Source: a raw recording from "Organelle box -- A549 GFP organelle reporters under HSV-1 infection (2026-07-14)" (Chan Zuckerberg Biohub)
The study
The archive films live A549 human lung adenocarcinoma cells, each well carrying one GFP-tagged organelle marker, uninfected or given mCherry-tagged herpes simplex virus 1 (HSV-1), on a spinning-disk confocal.

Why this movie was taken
It is one field of many (well D3, HSV-1 at MOI 3), in a collection that allows organelle reporters to be compared with and without virus; it was not chosen for what it shows. Top left: GFP labelled ATG101 (autophagosome formation sites), but this name is doubtful: the pattern matches EDC4 (P-bodies) on other plates, so lines may have been swapped. Top right: label-free phase. Bottom left: viral mCherry, which reports infected cells. Bottom right: Hoechst (DNA). GFP is a maximum projection that may not span the cells' whole depth; the others are single planes. Six frames, at 0, 3, 6, 9, 12 and 15 h after virus addition; 0.351 µm per pixel. Fluorescence has fixed contrast and gamma 0.7, and the brightest parts can saturate; there is no bleaching, drift or focus correction. Cells can move, divide or detach unseen between frames. Uninfected fields (wells A3, B3) are the controls.

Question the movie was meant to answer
Do the GFP pattern, cell shape, nuclear DNA stain and viral mCherry signal change over 15 h after virus addition, and if so when and in which cells?

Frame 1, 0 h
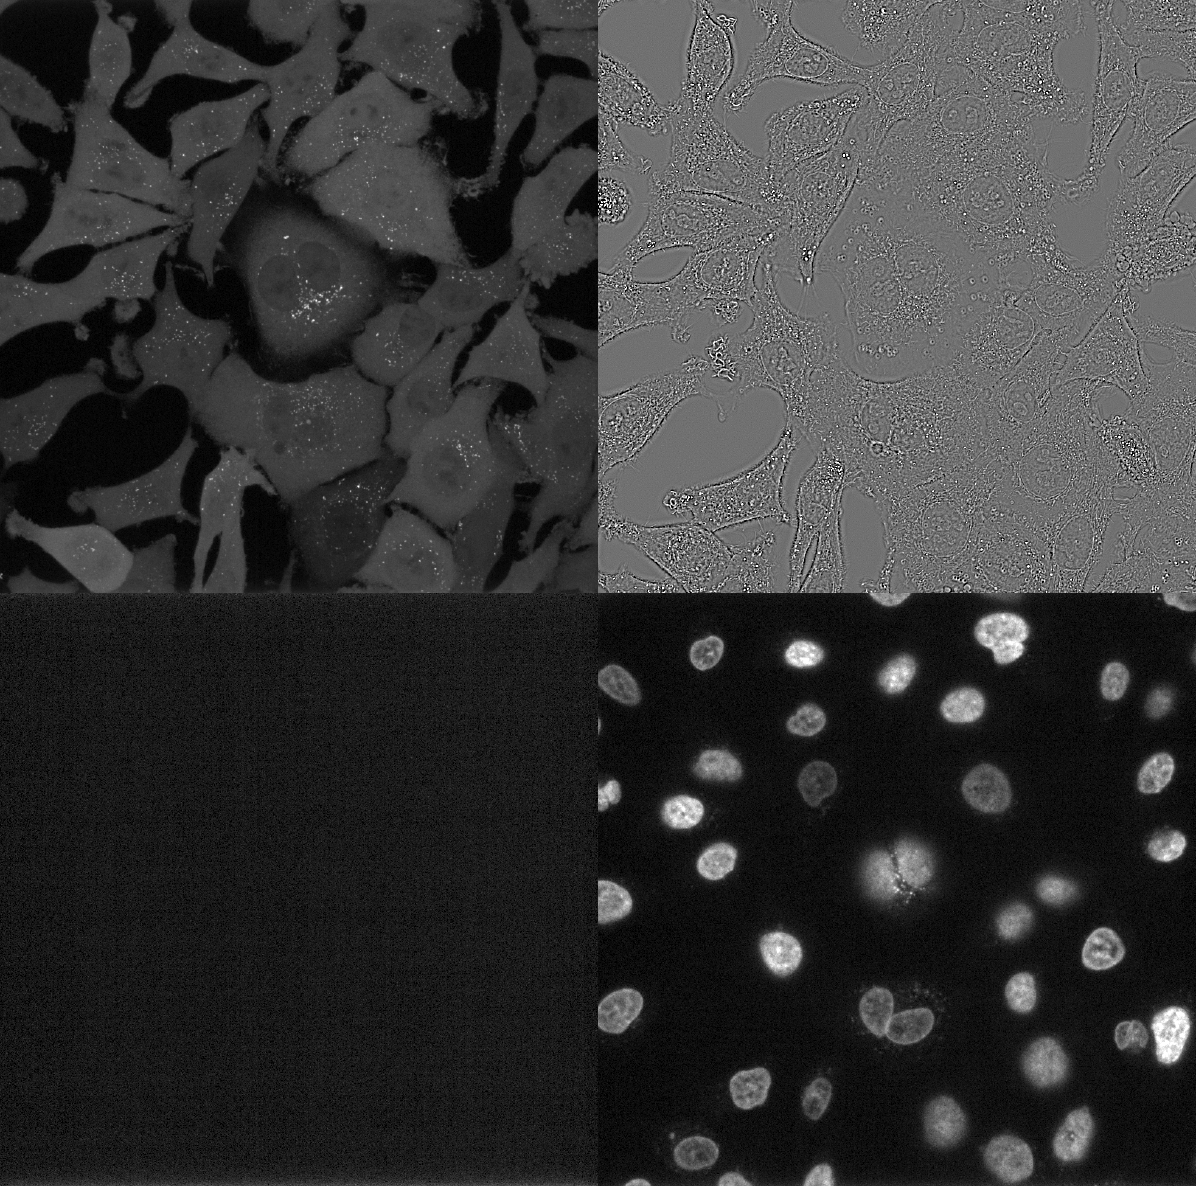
These A549 lung carcinoma cells are still in their pre-expression state. They are spread, attached and mostly polygonal or spindle-shaped, with smooth oval interphase nuclei whose Hoechst-stained chromatin is textured and broken by darker regions, probably nucleoli. No cell shows viral mCherry above background. That is expected at 0 h, because incoming HSV-1 must enter, send its capsid to a nuclear pore and release its genome before viral genes are expressed; this frame cannot tell which cells have taken up virus.

The GFP-tagged protein is split between a diffuse pool filling each cell and small cytoplasmic puncta, whose number varies from cell to cell. If the tag is on ATG101, a subunit of the ULK1 complex, puncta would mark sites where autophagosomes begin; if it is on EDC4, they would be P-bodies, condensates of mRNA-decapping factors. The pattern here cannot settle which. HSV-1 is known to interfere with both autophagy and host mRNA stability, so either pool could shift.

The population is uneven before infection takes hold: at least two large cells are binucleate, probably from failed division, and the central one gathers bright puncta beside its nuclei. Extranuclear Hoechst specks there may be dye in lysosomes or DNA fragments.

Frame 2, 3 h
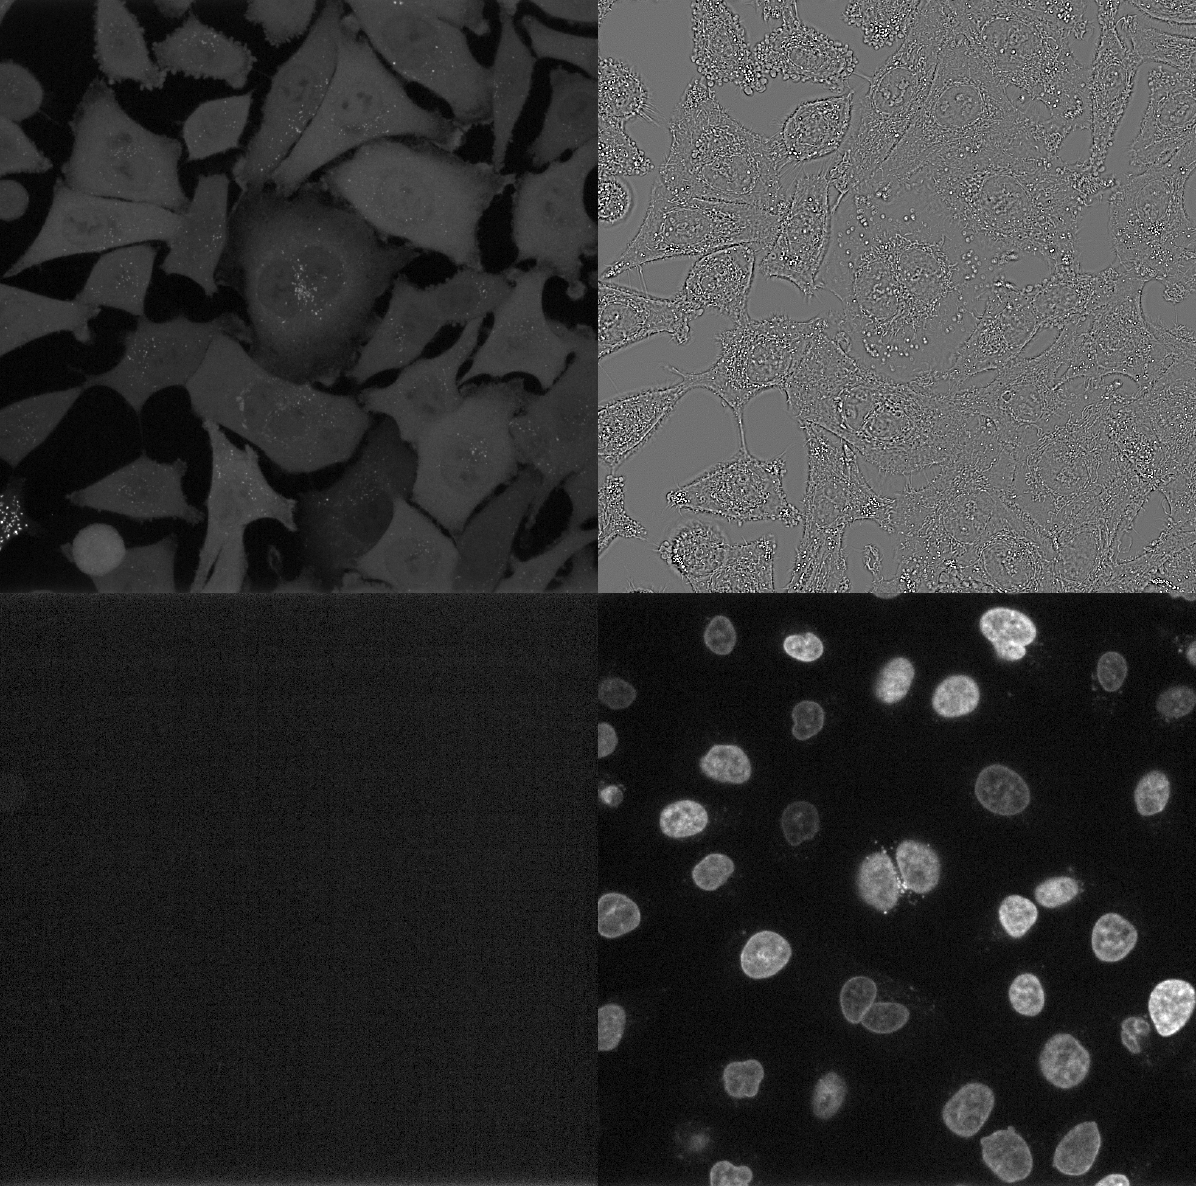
Most cells have lost many of their bright GFP puncta by 3 h: puncta per cell area fall to about a third of the starting density. Virus is not needed for this, because uninfected cells in well B3 and in one of two A3 fields lose as large a share over the same interval. The cells are therefore probably recovering from handling stress, with a focal shift as a possible contributor; any separate effect of the incoming viral mRNA-degrading protein vhs, or of autophagy control, cannot be picked out. The diffuse pool dims slightly too, so this frame does not show where the protein from the puncta went.

The central binucleate cell keeps its cluster, although its brightest puncta dim. A cell now at the lower-left margin has unusually bright, dense puncta; similar cells exist in uninfected wells from the start, so it more likely reflects a pre-existing difference than a response.

Viral mCherry remains at background except for a very faint signal in an already rounded cell at the left margin. Its small, compact nucleus makes autofluorescence of a dying cell as likely as early viral expression.

A bright GFP cell near the lower left has rounded up, through mitosis, detachment or early damage. Other nuclei stay textured, without clear viral remodelling; their crisper edges probably reflect focus.

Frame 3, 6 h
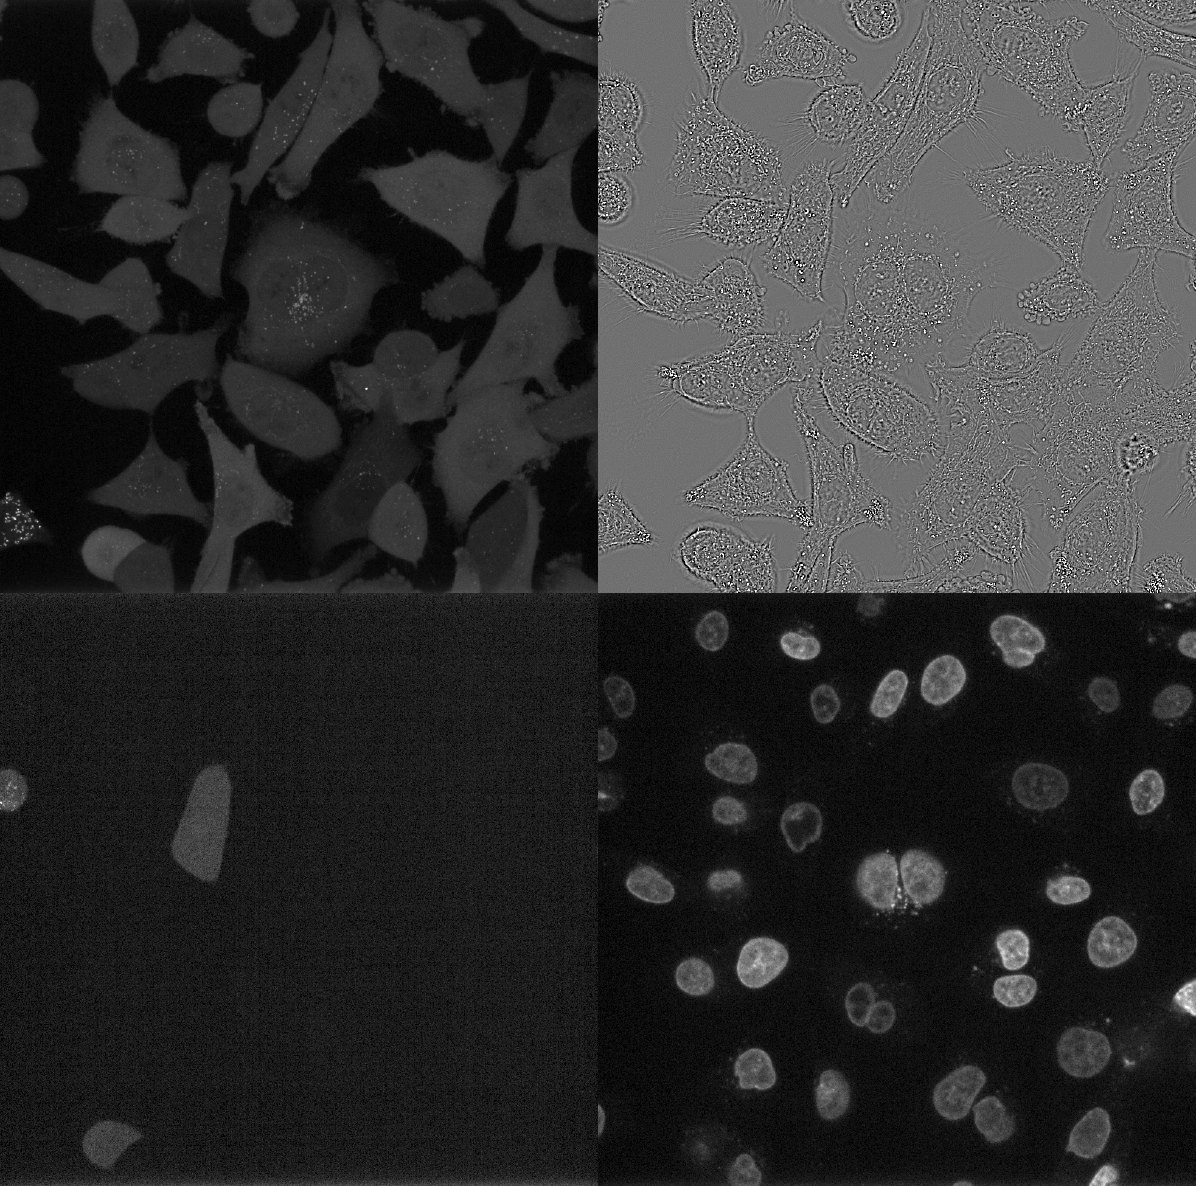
Viral gene expression is now under way in a few cells. mCherry fills a spindle-shaped cell just left of the central binucleate cell and the rounded, GFP-bright cell near the lower left, so infection looks a better explanation for that rounding than mitosis. The rounded cell at the left margin has also brightened, which favours viral expression over autofluorescence, though its bright specks leave some doubt.

The spindle-shaped cell's nucleus has changed too: Hoechst-stained chromatin now forms a rim around a dark interior. In other HSV-1 infections, growing viral replication compartments push host chromatin to the edge (PMC6832731), and that is probably happening here. Hollowing has begun without mCherry in the rounded cell above the spindle cell and, more mildly, in a dim binucleate pair; early infection is likely, though focus could contribute.

Many mCherry-negative cells have retracted, leaving thin retraction fibres, and cell cover falls from about 77% to 61% of the field. Uninfected cells spread and fill their gaps over the same hours, so retraction probably belongs to infection still below the reporter's threshold. GFP puncta persist in the spindle cell and some neighbours, and their overall density holds at its 3 h level.

One mCherry-negative cell, spread at 3 h with a lobed nucleus, has shrunk into a blebbed ball with faint DNA, probably dying.

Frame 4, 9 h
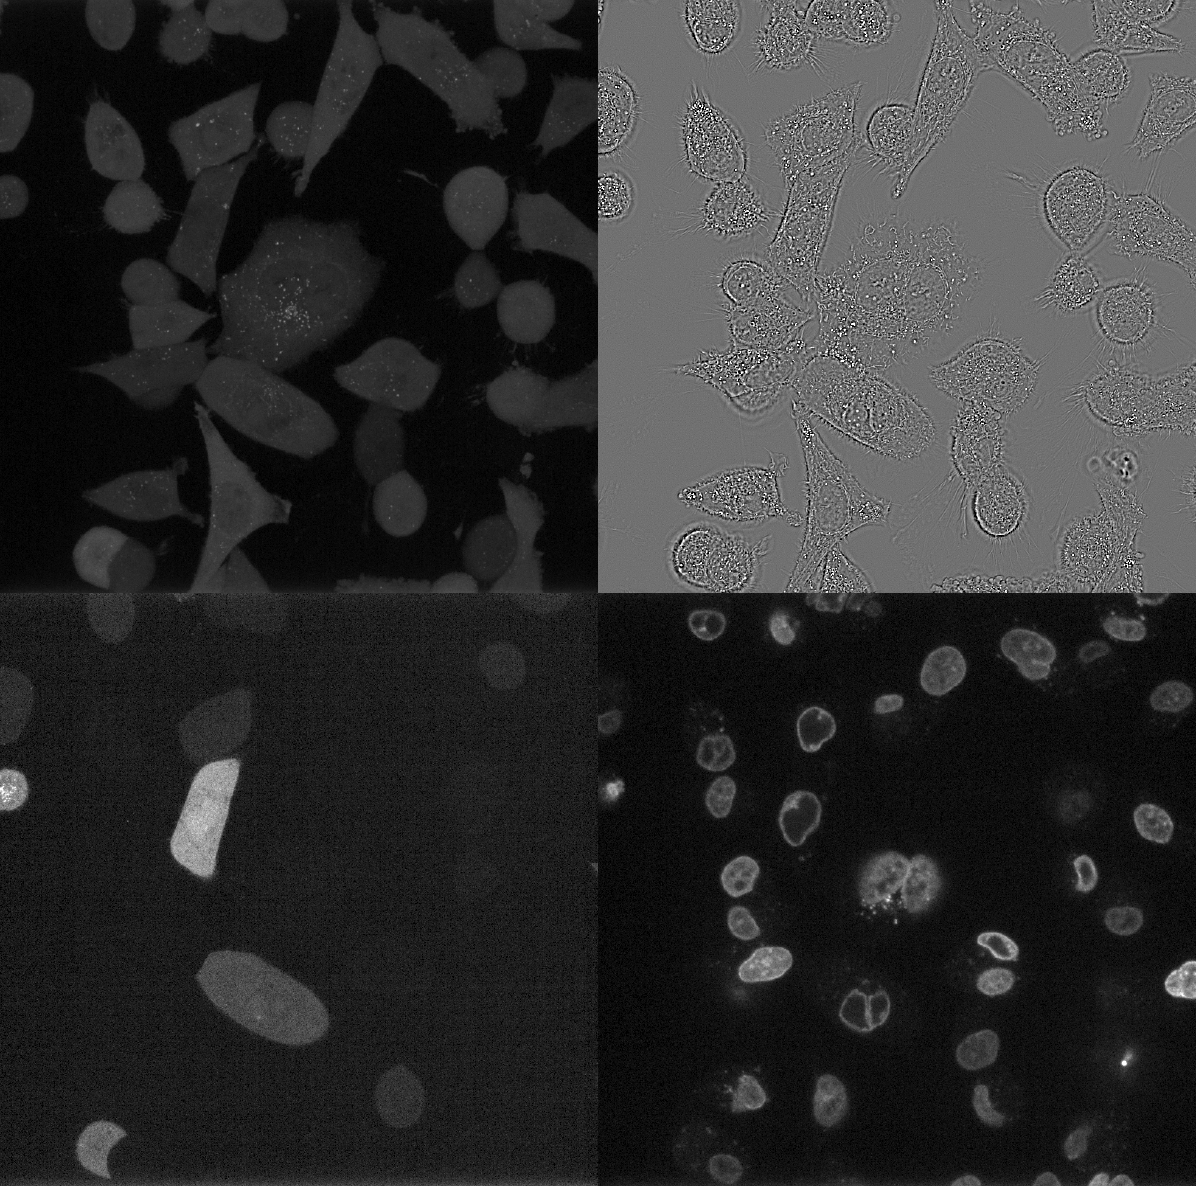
Infection has spread through the population and deepened in individual cells, with about 11 of 37 nuclei now in mCherry-positive cells against 3 at 6 h. The spindle-shaped cell's mCherry has risen steeply, and signal now appears in the oval binucleate cell below the central one, in the cell directly above the spindle cell, and more faintly in several rounded cells. This staggered onset probably reflects differences in viral dose and cell state.

The nuclei reveal a sequence: the oval cell and the cell above the spindle cell had begun to hollow at 6 h without mCherry, so that was probably early infection. Their chromatin is now in thin rims, as in the spindle cell, consistent with expanding replication compartments. Two neighbours to the right of the oval cell, separate at 3 h and overlapping at 6 h, now share one outline. They may have fused, as HSV-1 glycoproteins can make cells do (PMC8472851), or overlap tightly; one nucleus is rimmed and the other textured, without clear mCherry.

The spindle cell has few GFP puncta left, but its newly positive neighbour keeps bright ones. The central binucleate cell remains mCherry-negative, with textured nuclei and clustered puncta. Retraction and rounding have increased, including in mCherry-negative cells, while uninfected cells keep spreading, so infection is the likely cause. Rounding can reverse: the cell above the spindle cell was round at 6 h and has spread again.

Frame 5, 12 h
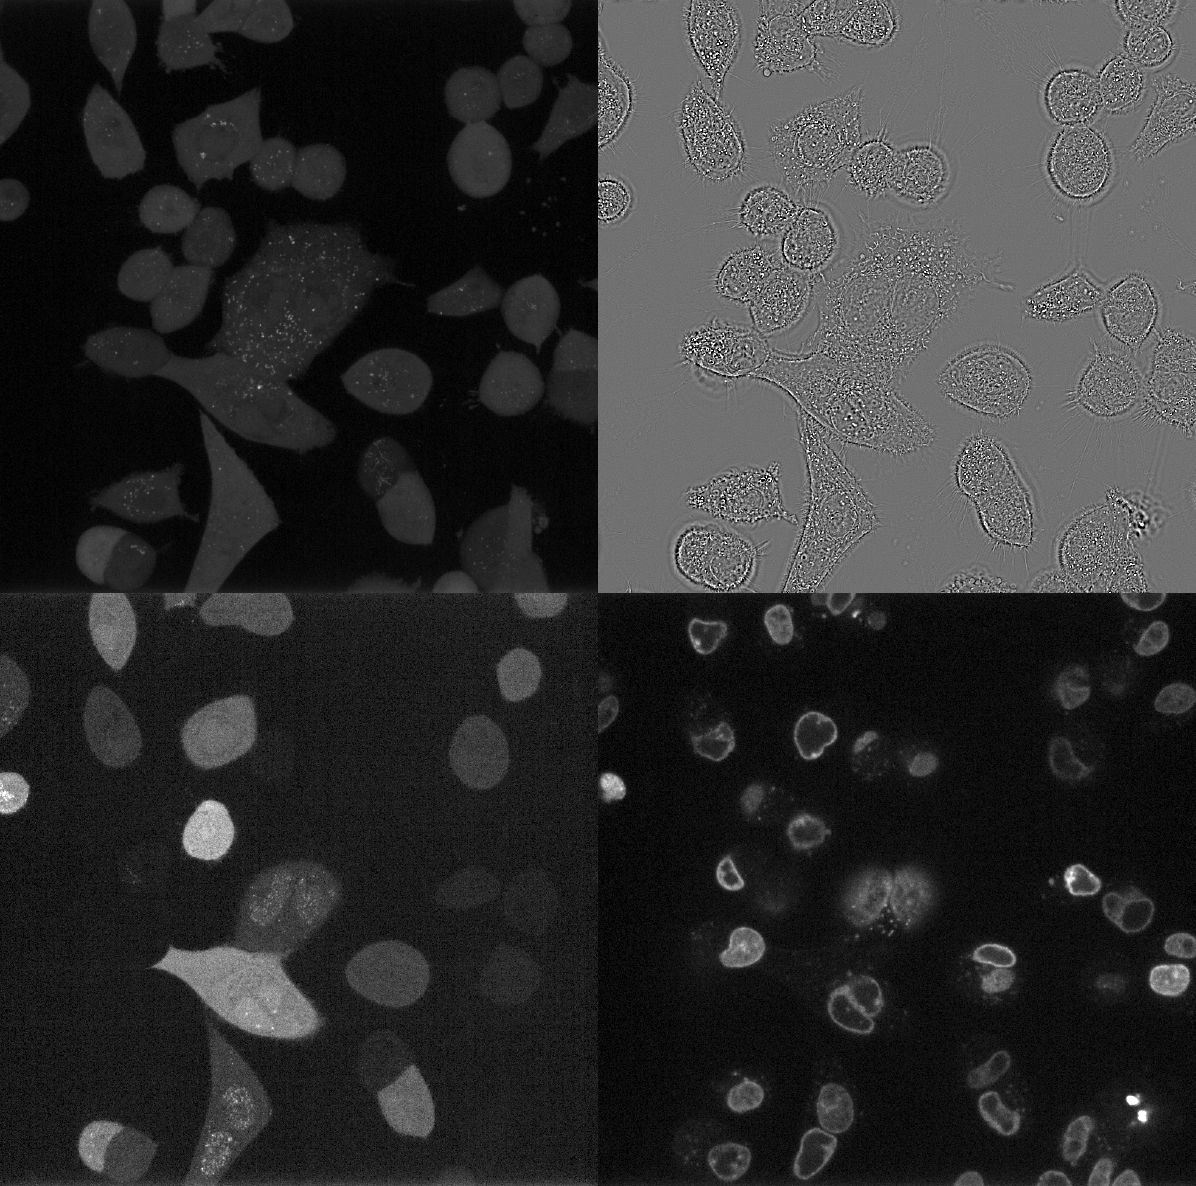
Viral gene expression has now reached about half the population. Diffuse mCherry rises in the oval binucleate cell and the polygonal cell above the spindle cell, and appears in many formerly negative cells. The brightest, the spindle cell, has rounded up, consistent with viral loss of adhesion and cytoskeletal tension, although rounding also continues in weakly positive cells. The right-hand oval cell, formed from two outlines, now carries equal mCherry across both halves, which favours a shared cytoplasm.

The late-responding central binucleate cell has joined in: its mCherry forms many fine specks over both nuclei, as in the triangular cell below. That cell now shows two nuclei, only one of them rimmed, yet both carry specks, so specks and chromatin displacement are not tied together. If the tagged viral protein is a capsid or replication protein, these are probably nuclear assembly or replication sites; the tag's identity is not given.

The central cell's GFP puncta have dispersed from their juxtanuclear cluster throughout the cytoplasm and become more numerous, perhaps through altered microtubule transport or new assembly. The oval cell also shows clear puncta despite strong mCherry, so infection does not simply remove them. The central nuclei look hazier, but focus could explain that.

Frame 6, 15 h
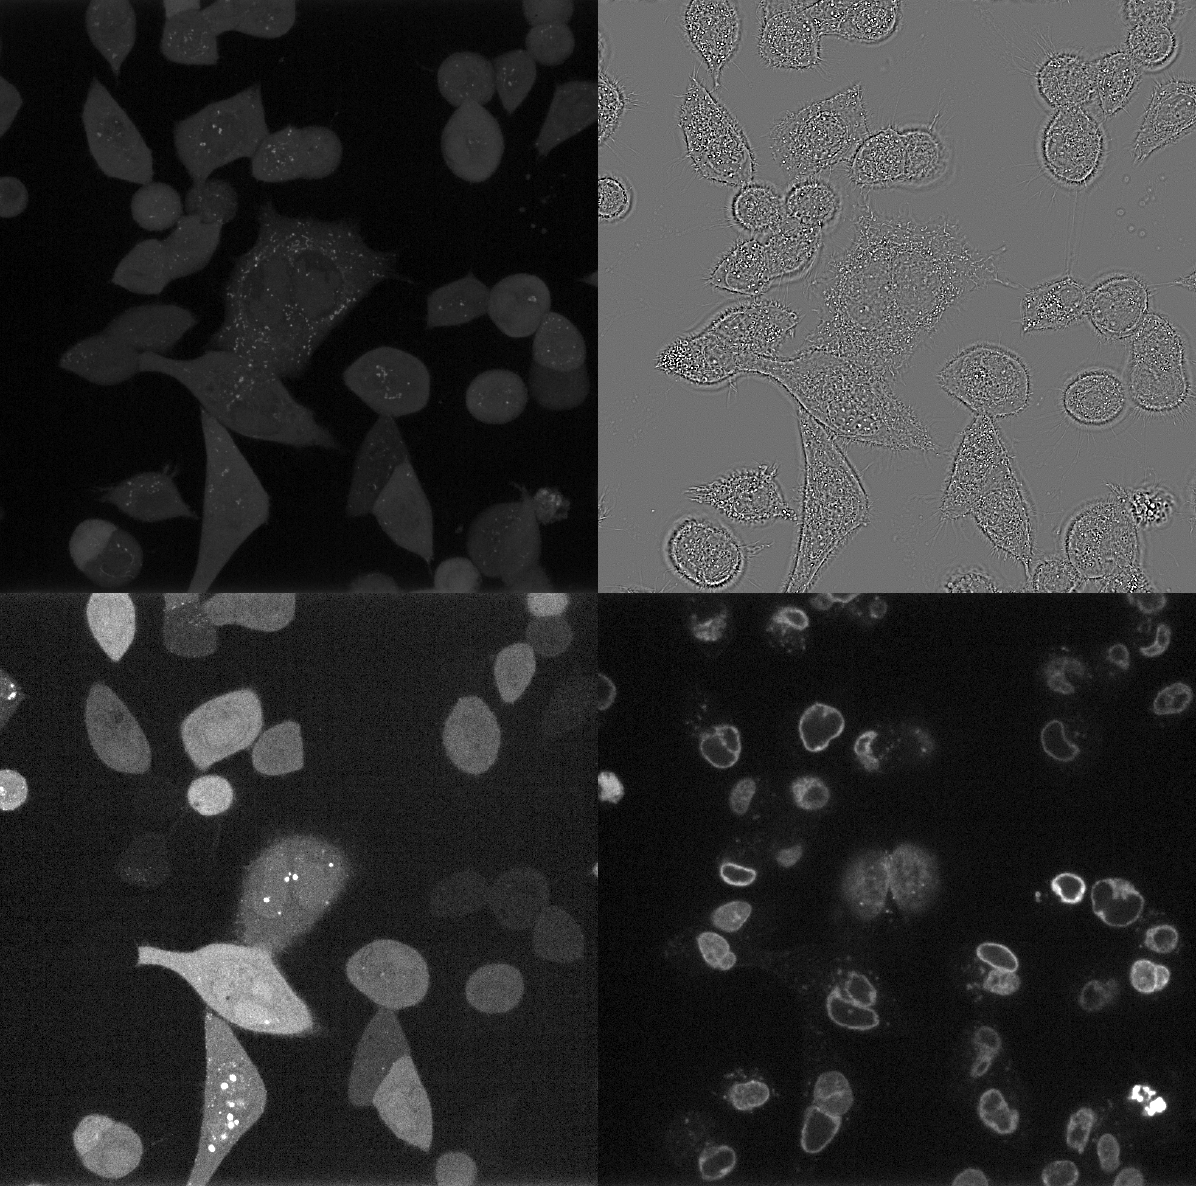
Infection has moved into a late, uneven phase. In the central binucleate cell and the triangular cell below it, the many fine mCherry specks over the nuclei have given way to a few large, bright foci while diffuse mCherry rose. A cell cut by the left margin, above the long-rounded one, shows a similar change. Small sites probably fused, or a few outgrew the rest; in other work, badly tolerated tags on the capsid protein VP26 also aggregate in nuclei (PMC3432071). The central nuclei still lack a chromatin rim, and the triangular cell has foci over both its rimmed and its unrimmed nucleus, so this pattern does not require one.

New cells continue to switch on, including one beside the polygonal cell, and about 70% of nuclei now lie in mCherry-positive cells. A large hollow nucleus in a weakly positive cell again suggests that remodelling can precede strong mCherry.

GFP puncta persist in the central and oval cells, but the diffuse GFP pool has faded by about 40% since 0 h, in mCherry-positive and negative cells alike, against about 20% or no loss in uninfected fields. Virus-driven host shutoff is a plausible cause (PMC7235440). Some rounded cells, including a pair below the right-hand oval cell, have elongated again, so rounding is not always lasting. The blebbed, mCherry-negative cell that collapsed by 6 h still carries the bright, fragmented DNA it already showed at 12 h; why it died is unknown.

